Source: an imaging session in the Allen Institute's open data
# Fast motion quiets the upper layers of visual cortex, and a thin band of cells answers it

In this mouse, an empty grey screen kept the upper layers of primary visual cortex about as busy as any drifting stripes did, and far busier than most. When bold stripes raced across the screen, the combined activity of 2,650 neurons fell to a quarter of its grey-screen level, and two cells in three were suppressed. The cortex was not blind to the stripes. The remaining activity reported their direction almost without error, and the neurons that liked them best were concentrated in a band about 260 µm below the surface. When the stripes vanished, the quieted tissue briefly fired harder than it did on grey.

## The circuit and the experiment

Primary visual cortex, or V1, receives the eye's signals through the thalamus, chiefly in layer 4. Layer 4 drives layers 2 and 3 above it, which pass the result to other cortical areas. Layer 1, at the surface, holds a sparse set of inhibitory cells. Most neurons below it are excitatory, and their firing is controlled by several kinds of inhibitory interneuron, named for the proteins they make: parvalbumin, somatostatin and VIP.

The animal was a four-month-old female whose neurons, excitatory and inhibitory alike, carried the calcium indicator jGCaMP8s, tethered to ribosomes to keep it in the cell body. A two-photon microscope followed eight planes of V1, each 400 µm wide, at depths from 43 to 338 µm. Each was imaged 9.5 times a second for about an hour. Judging by depth, the planes ran from layer 1 into layer 4. Cell types could not be told apart.

The head-fixed mouse had no task. She watched 1,091 drifting gratings, each moving in one of eight directions for two seconds and followed by one second of grey. Contrast blocks showed slow gratings, drifting at 1 cycle per second (1 Hz), at 5 to 80% contrast. Speed blocks showed 80% gratings at 1 to 15 Hz, or 25 to 375 degrees per second. Each kind of block ran twice, with six minutes of grey at the midpoint. On 29 trials the grating was left out. These blanks define the grey-screen level, joined by the long grey period for some single-cell measures. The mouse mostly sat still, shifting her wheel 12% of the time and advancing only about three metres.

The logged stimulus times ran 20 seconds ahead of the neurons' responses and were realigned. The identity of each grating was recovered with help from the cells, which rippled in time with the stripes at the five expected rates and changed their responses step by step with contrast. Below, "firing" means activity inferred from calcium, and responses refer to the last 1.5 seconds of a grating unless stated otherwise.

## 1. Stronger and faster gratings leave less activity

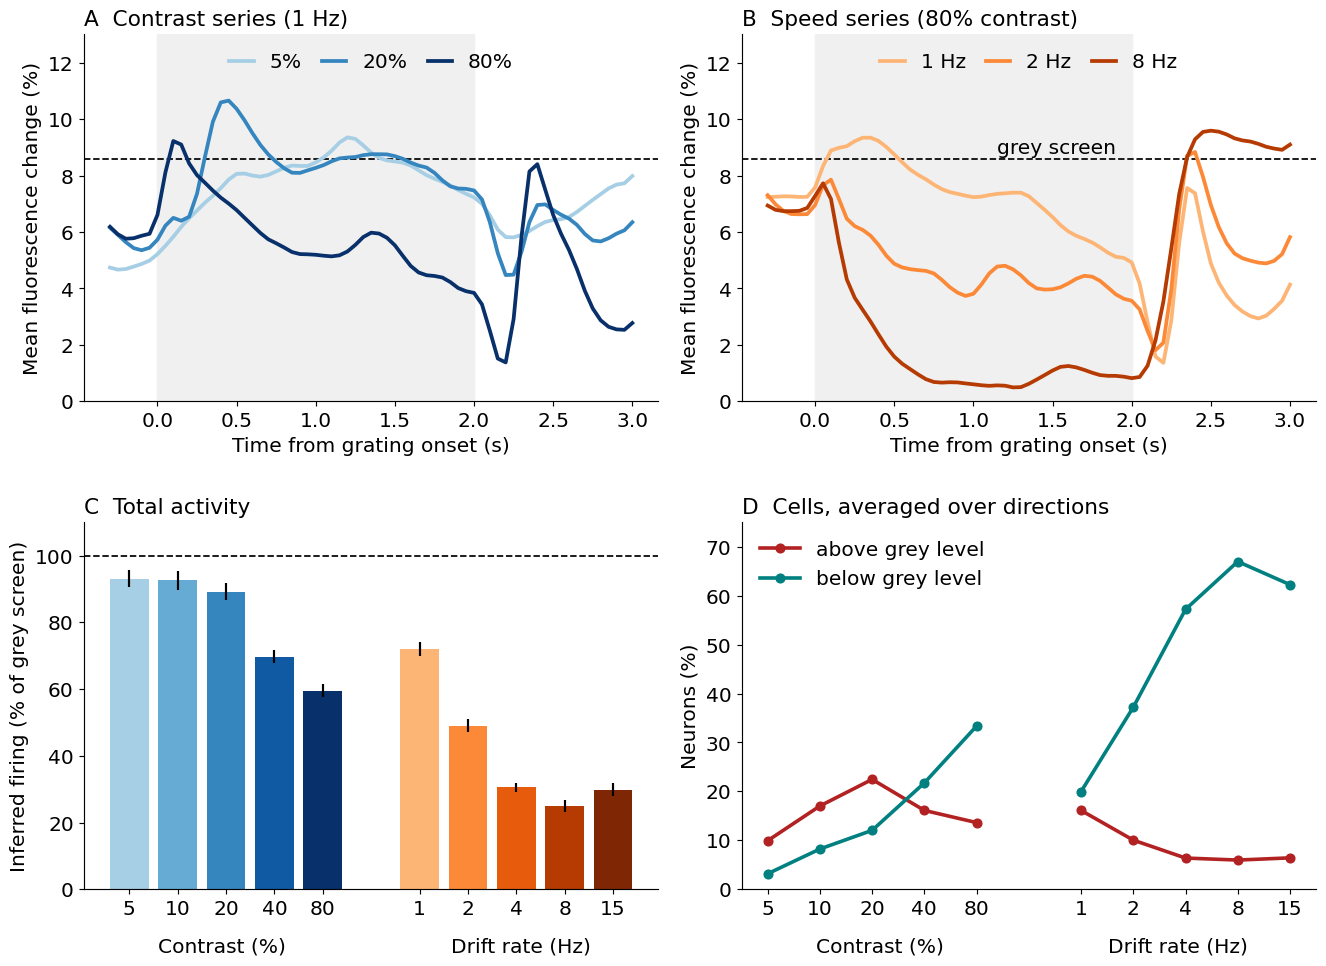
*Average activity of all neurons (A, B), total firing (C), and the share of cells significantly above or below their grey-screen level (D). Shading marks the grating and dashed lines the grey-screen level.*

Many single neurons behaved as V1 neurons should: 57% were excited by at least one grating. But each grating excited a minority and held down many others. Faint gratings left the total nearly unchanged, at 89 to 93% of the grey-screen level for contrasts up to 20%. At 80% contrast the total fell to 60%. Speed lowered it further, to 49% at 2 Hz, 31% at 4 Hz, 25% at 8 Hz and 30% at 15 Hz. The fall under fast gratings was half complete in about 0.2 seconds.

At 8 Hz, averaged over directions, 67% of neurons were suppressed and 6% excited. Layer 1 shared in the quiet. Gratings of 4 to 15 Hz suppressed 29 of its 44 cells and, averaged over directions, excited none. Yet the population pattern on a single held-out trial identified the direction correctly 98% of the time at 8 Hz and 94% at 15 Hz, where chance is 12.5%. Three quarters of the activity could go while the message about direction stayed.

The drop reflects the neurons and not a dimming of the image. It was present in raw fluorescence, and was about twice as large in cell bodies as in the tissue around them. Large calcium transients fell from 4.9 per cell per minute on blanks to 1.1 at 8 Hz. The drop recurred in both halves of the hour and on trials when the mouse was still.

The effect of slow gratings is less secure. At 80% contrast and 1 Hz, large transients became only slightly rarer, if at all. Measured against the long grey period instead of the blanks, faint gratings came out 1 to 5% above grey, while 8 Hz gratings still came out at 28%.

One candidate mechanism is broad inhibition. Somatostatin cells are known to respond to large, high-contrast gratings of any direction (Millman and colleagues, 2020). A fast grating might go on recruiting inhibition after it has become too fast to excite most of the cells being inhibited. This session did not find a large inhibitory population doing so: only 15 neurons were excited by all eight directions of fast motion. The inhibitory cells might lie deeper or give weak calcium signals. Alternatively, fast gratings might withdraw a steady excitatory drive that the grey screen sustains.

## 2. Neurons that prefer fast motion gather in a narrow band

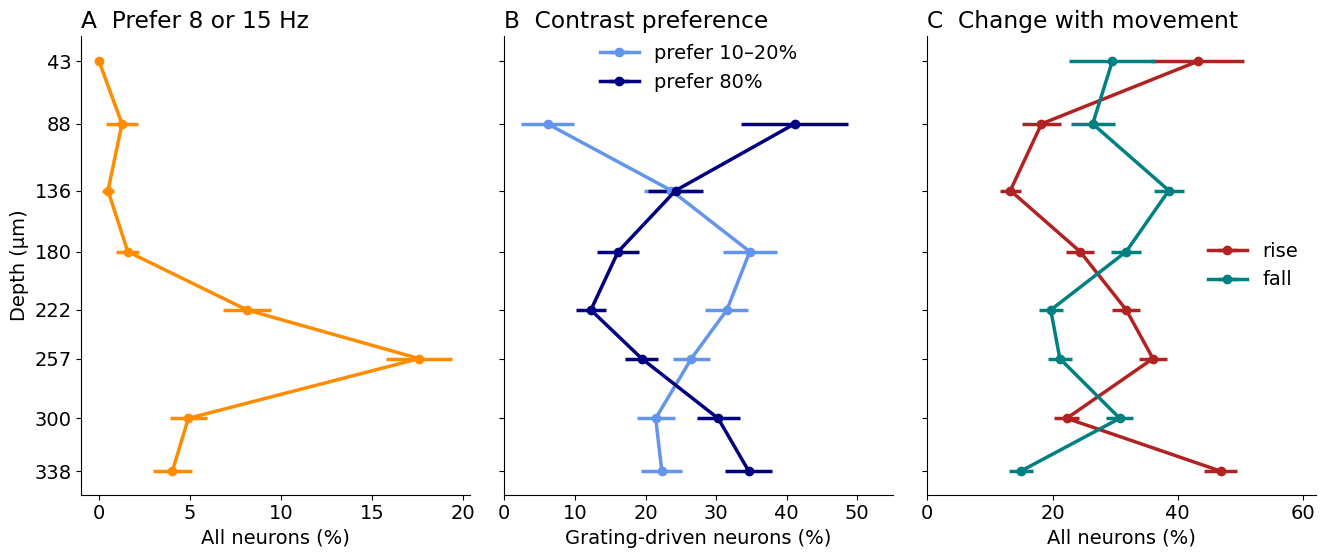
*Three properties change with depth in different ways. Bars show standard errors across cells. Too few layer 1 cells were driven by gratings to appear in B.*

Most responsive cells preferred slow motion. Of 1,144 neurons excited during the speed blocks, 64% responded best to the slowest grating. Only 158 preferred 8 or 15 Hz, and half of those lay in a single plane.

At 257 µm, 18% of all neurons preferred fast motion. The share was 8% one plane higher, at 222 µm, and 4 to 5% in the two planes below. From 180 µm upward it was about 1%. The profile suggests a band roughly 60 µm thick, probably near the border of layers 3 and 4, although planes about 40 µm apart give only a coarse measure. These neurons were selective: the typical one responded about four times as strongly to its best direction as to the opposite one. Even in their plane, total firing at 8 Hz fell to about 40% of the grey-screen level.

The band was not simply the place where cells were easiest to see. Among neurons that responded at all in the speed blocks, 30% preferred fast motion at 257 µm, against 3% in the upper planes and 8 to 9% in the lower ones. The planes at 180 and 257 µm had nearly the same noise. The peak appeared in each half of the trials and when the mouse was still. Nor did it leak in from the plane imaged at the same instant, which held almost no such cells.

Other work shows that layer 2/3 is not uniform in its outputs. Cells projecting to medial visual areas are biased toward its top, while those projecting to lateral areas are spread through its depth (Major and colleagues, 2025). The band lies about where the main thalamic input should begin. One guess is that it is a sublayer with its own access to fast thalamic signals, which relays rapid motion to particular higher areas. Neither its inputs nor its targets were observed here.

## 3. Many neurons prefer a faint grating to a bold one

Of about 1,300 neurons excited during the contrast blocks, 26% responded significantly more to 10–20% contrast than to 80% in their best direction, given equal numbers of trials. About as many, 23%, did the reverse. Bold gratings evoked a quick, fading burst, so when the first half second is included the balance tips slightly their way, at 22% to 26%.

The preference for faint stripes was strongest just above the fast band. Low-contrast cells outnumbered high-contrast cells by 35% to 16% at 180 µm, and by 32% to 12% at 222 µm. At 338 µm the balance had reversed, at 22% to 35%, and the small sample at 88 µm also favoured high contrast.

Faint gratings were handled slowly but accurately. Population firing peaked about 0.35 seconds after the onset of a 20% grating, against 0.1 seconds for an 80% grating. Even at 5% contrast, direction could be read correctly on 88% of trials. At that contrast, 46% of the responding cells favoured two neighbouring directions, where chance would give the most popular pair about 36%. The bias appeared in both blocks and was absent at 80%. If the standard stimulus order holds, those directions are front-to-back motion and an adjacent diagonal.

This agrees with Millman and colleagues, who found low-contrast preference and a front-to-back bias in layer 2/3 of mouse V1. They proposed that faint stimuli excite VIP cells, which restrain somatostatin cells and so release the excitatory neurons. The present session shows the pattern in a mouse that hardly ran, and suggests that it peaks partway down the layer.

## 4. Slow and fast gratings leave different aftermaths

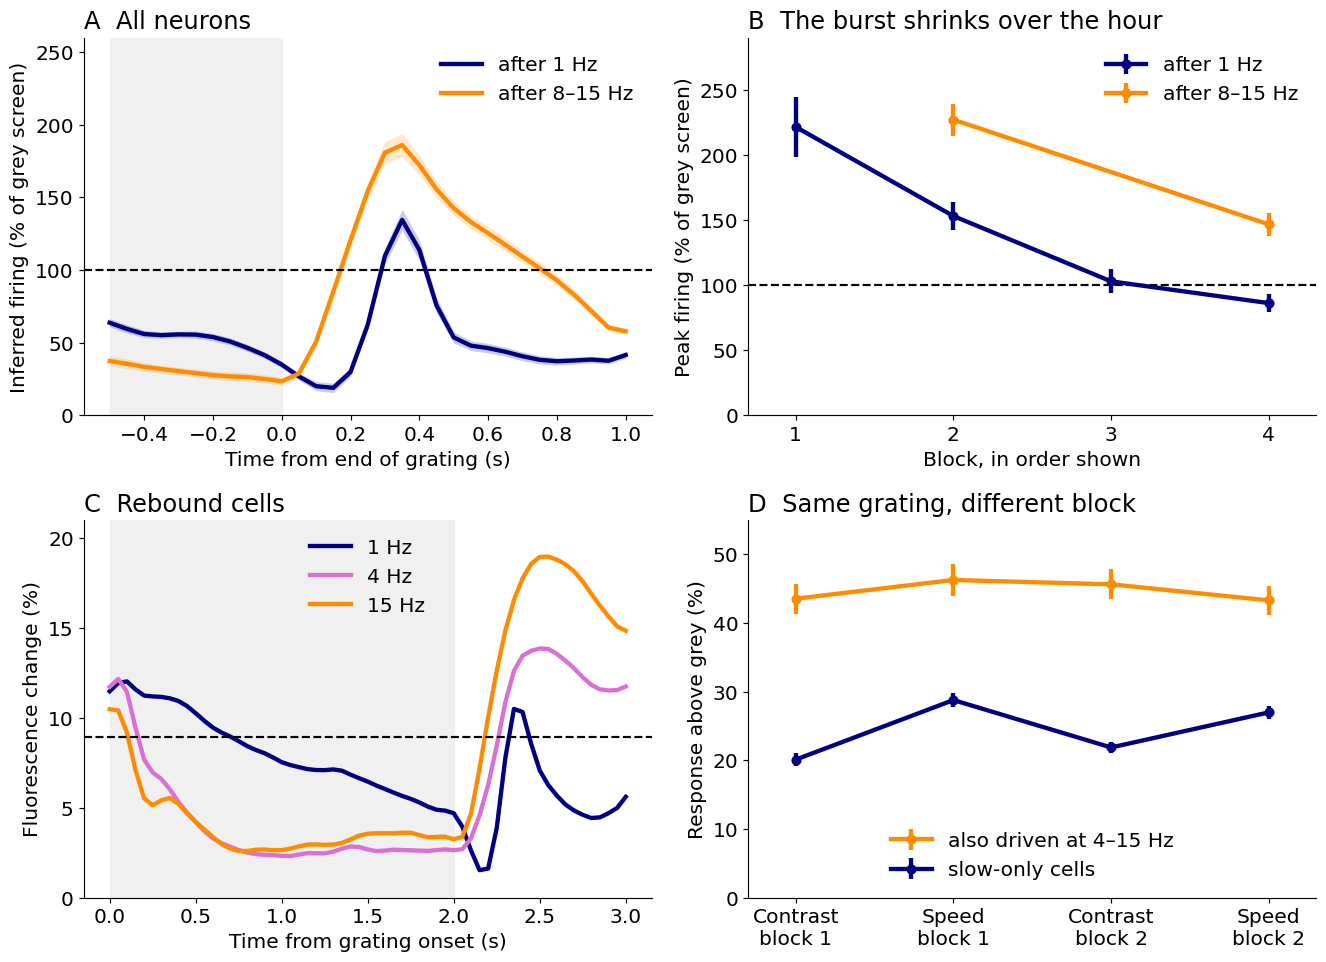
*Firing after a bold grating ends (A), its peak in each block (B), cells that rebound after fast gratings, shown on trials not used to pick them (C), and responses to an identical 1 Hz, 80% grating in successive blocks (D). Dashed lines mark the grey-screen level.*

When a bold, slow grating disappeared, the population first became quieter still. Averaged over the session, firing sank to about 20% of the grey-screen level at 0.15 seconds, leapt to about 130% at 0.35 seconds, and collapsed to about 40% for the rest of the pause. The burst was widespread, with 72% of neurons rising out of the dip.

After an 8 or 15 Hz grating there was no further dip. Firing climbed directly to about 185% and stayed above the grey-screen level until roughly three quarters of a second had passed. Between a sixth and a third of neurons overshot their grey-screen level, depending on which grey periods serve as the reference. These rebound cells reached about twice their grey-screen signal after 15 Hz, but stayed below it, on average, after 1 Hz. The rebound did not repay the loss: over a whole cycle of grating and pause, 8 Hz gratings still left only 55% of the grey-screen firing.

Both bursts kept their timing but shrank over the hour. The peak after slow gratings fell from about 220% in the first block to 86% in the last, and the peak after fast ones from about 225% to 145%. Meanwhile the population's spontaneous swings in activity shrank by about 40%, and the mouse fidgeted nearly twice as much in the second half. She may have grown more alert, or the cortex may have habituated.

The two aftermaths favoured partly different cells. The pattern across neurons repeated well between separate sets of trials at the same speed, with correlations of about 0.9, but correlated only about 0.4 between slow and fast.

In anaesthetised mice, pyramidal cells in V1 can rebound when artificially imposed inhibition ends (Shapiro and colleagues, 2025). Simple release from inhibition does not explain everything here, however. The most deeply suppressed cells did not rebound most. Rebound cells were suppressed about equally at 4 and 15 Hz, yet overshot roughly twice as far after 15 Hz. One possibility is that fast gratings tire a pathway tuned to rapid change, which normally restrains these cells. The dip and burst after slow gratings could instead be a wave of inhibition, set off by the stripes' disappearance, followed by a brief recovery.

## 5. The same grating evokes more when it comes among fast ones

One stimulus, the 1 Hz grating at 80% contrast, appeared in both kinds of block. The cortex did not treat it the same way in each.

Among the neurons it excited, about 700 were not significantly driven by anything at 4 Hz or above. In these slow-only cells, the response was about 35% larger in the speed blocks. Across the four blocks their fluorescence rose 20, 29, 22 and 27% above grey, an alternation that steady drift cannot produce. The other 400 or so neurons, which fast gratings also excited, did not change on average: they gave about 45% in both kinds of block.

The difference held when the mouse was still and among cells with broadly similar response sizes. It also held when the preceding grating was identical in the two settings. It built up over minutes, with responses growing by about a third from the first quarter of each speed block to the last. It therefore reflects a history longer than one trial, and is more than the tail of a rebound.

The simplest reading is adaptation that depends on use. In a contrast block every grating is slow, so slow-only cells and their inputs are called on again and again. In a speed block they rest through most trials and recover. Cells that respond across speeds get no such rest. If so, minutes of mostly fast motion leave about a quarter of these neurons more sensitive to a slow pattern. The recording cannot tell whether the adaptation lies in the cells or upstream.

## 6. A few cells show the extremes

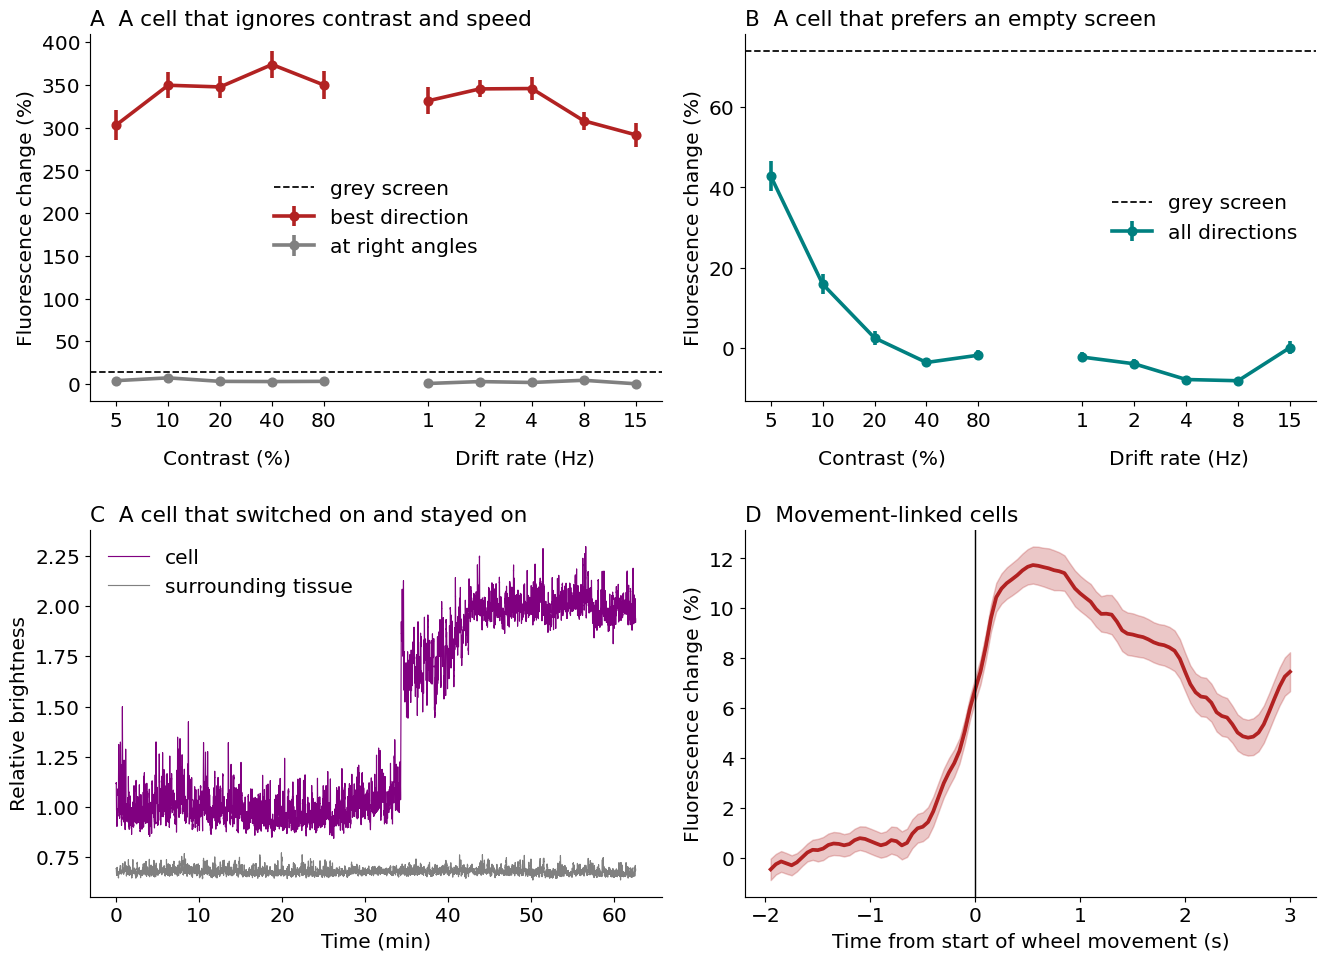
*Three unusual neurons (A–C), and the 5% of cells most strongly recruited at the start of movement, shown on bouts not used to pick them (D).*

One neuron at 136 µm ignored almost everything that mattered to its neighbours. In its best direction, its fluorescence rose by about 290 to 370% at every contrast from 5 to 80% and every rate from 1 to 15 Hz. It responded on all 137 such trials, and also strongly to the opposite direction. Its weakest response in the best direction was four times its largest on 264 trials at right angles. It was a nearly perfect detector of one orientation. Indicator saturation may have flattened its responses, but cannot explain how a 5% grating drove it so hard. Only seven neurons were excited at every contrast and speed with less than a twofold variation.

Another neuron in the same plane did the reverse. It was highly active on grey, lost about 40% of that signal to a 5% grating, and was essentially silent from 20% upward, whatever the direction. Its activity signalled that the screen was empty. Suppression by contrast is known in VIP cells, but this cell's type is unknown.

A third, at 257 µm, brightened abruptly 34 minutes into the session, while the screen was grey and the mouse still. It settled at about twice its former brightness and had not recovered 28 minutes later. The surrounding tissue did not change, and no other cell shifted comparably. This looks more like a single neuron losing control of its calcium than like a signal.

## 7. Fidgeting raises some cells and lowers others, depending on depth

With the average visual response set aside, 28% of neurons became more active when the mouse shifted the wheel and 26% became less active. Fewer than 1% would pass the same test by chance. At 136 µm, 13% rose and 39% fell, whereas at 338 µm, 47% rose and 15% fell. This was no simple gradient. At 300 µm more cells fell than rose, and the largest proportional gain was in layer 1, where 19 of the 44 cells rose and total firing grew by about two thirds.

Movement also eased the suppression by slow gratings. Total firing during the 80% gratings of the contrast blocks was 57% of the grey-screen level in stillness and 74% during movement. At 8 Hz the difference, 24% against 33%, was within chance, and at 15 Hz there was none, so fast gratings quieted even a restless mouse's cortex. Movement did not raise total firing on the grey screen. These comparisons rest on few moving trials, but fit the finding that movement's effects in V1 depend on visual context (Pakan and colleagues, 2016).

Across 70 movement bouts, the most strongly recruited cells began to rise about 0.35 seconds before the wheel moved and peaked about half a second after. The lead remained in the 31 bouts with the cleanest starts. An arousal or motor-related input arriving ahead of the movement is a plausible cause. No pupil or face measurements were available, though, so an earlier eye or body movement cannot be excluded. Brain motion probably contributes to some of the decreases. With inferred firing, which is less sensitive to slow brightness changes, the falling share at 136 µm halved to 19%, while the rising share at 338 µm held at 44%.

## What this session suggests

In this patch of cortex, a grating mostly changed which neurons were active and, after its first half second, seldom added to the total. Depth helped to determine which cells remained: faint patterns were favoured at 180 to 220 µm, cells preferring fast ones were commonest near 260 µm, and bold patterns and movement recruited many cells near 340 µm. All of this comes from one site in one quiet mouse, viewing stripes of a single width. Whether the fast band is a general feature of mouse V1 needs other animals to settle.

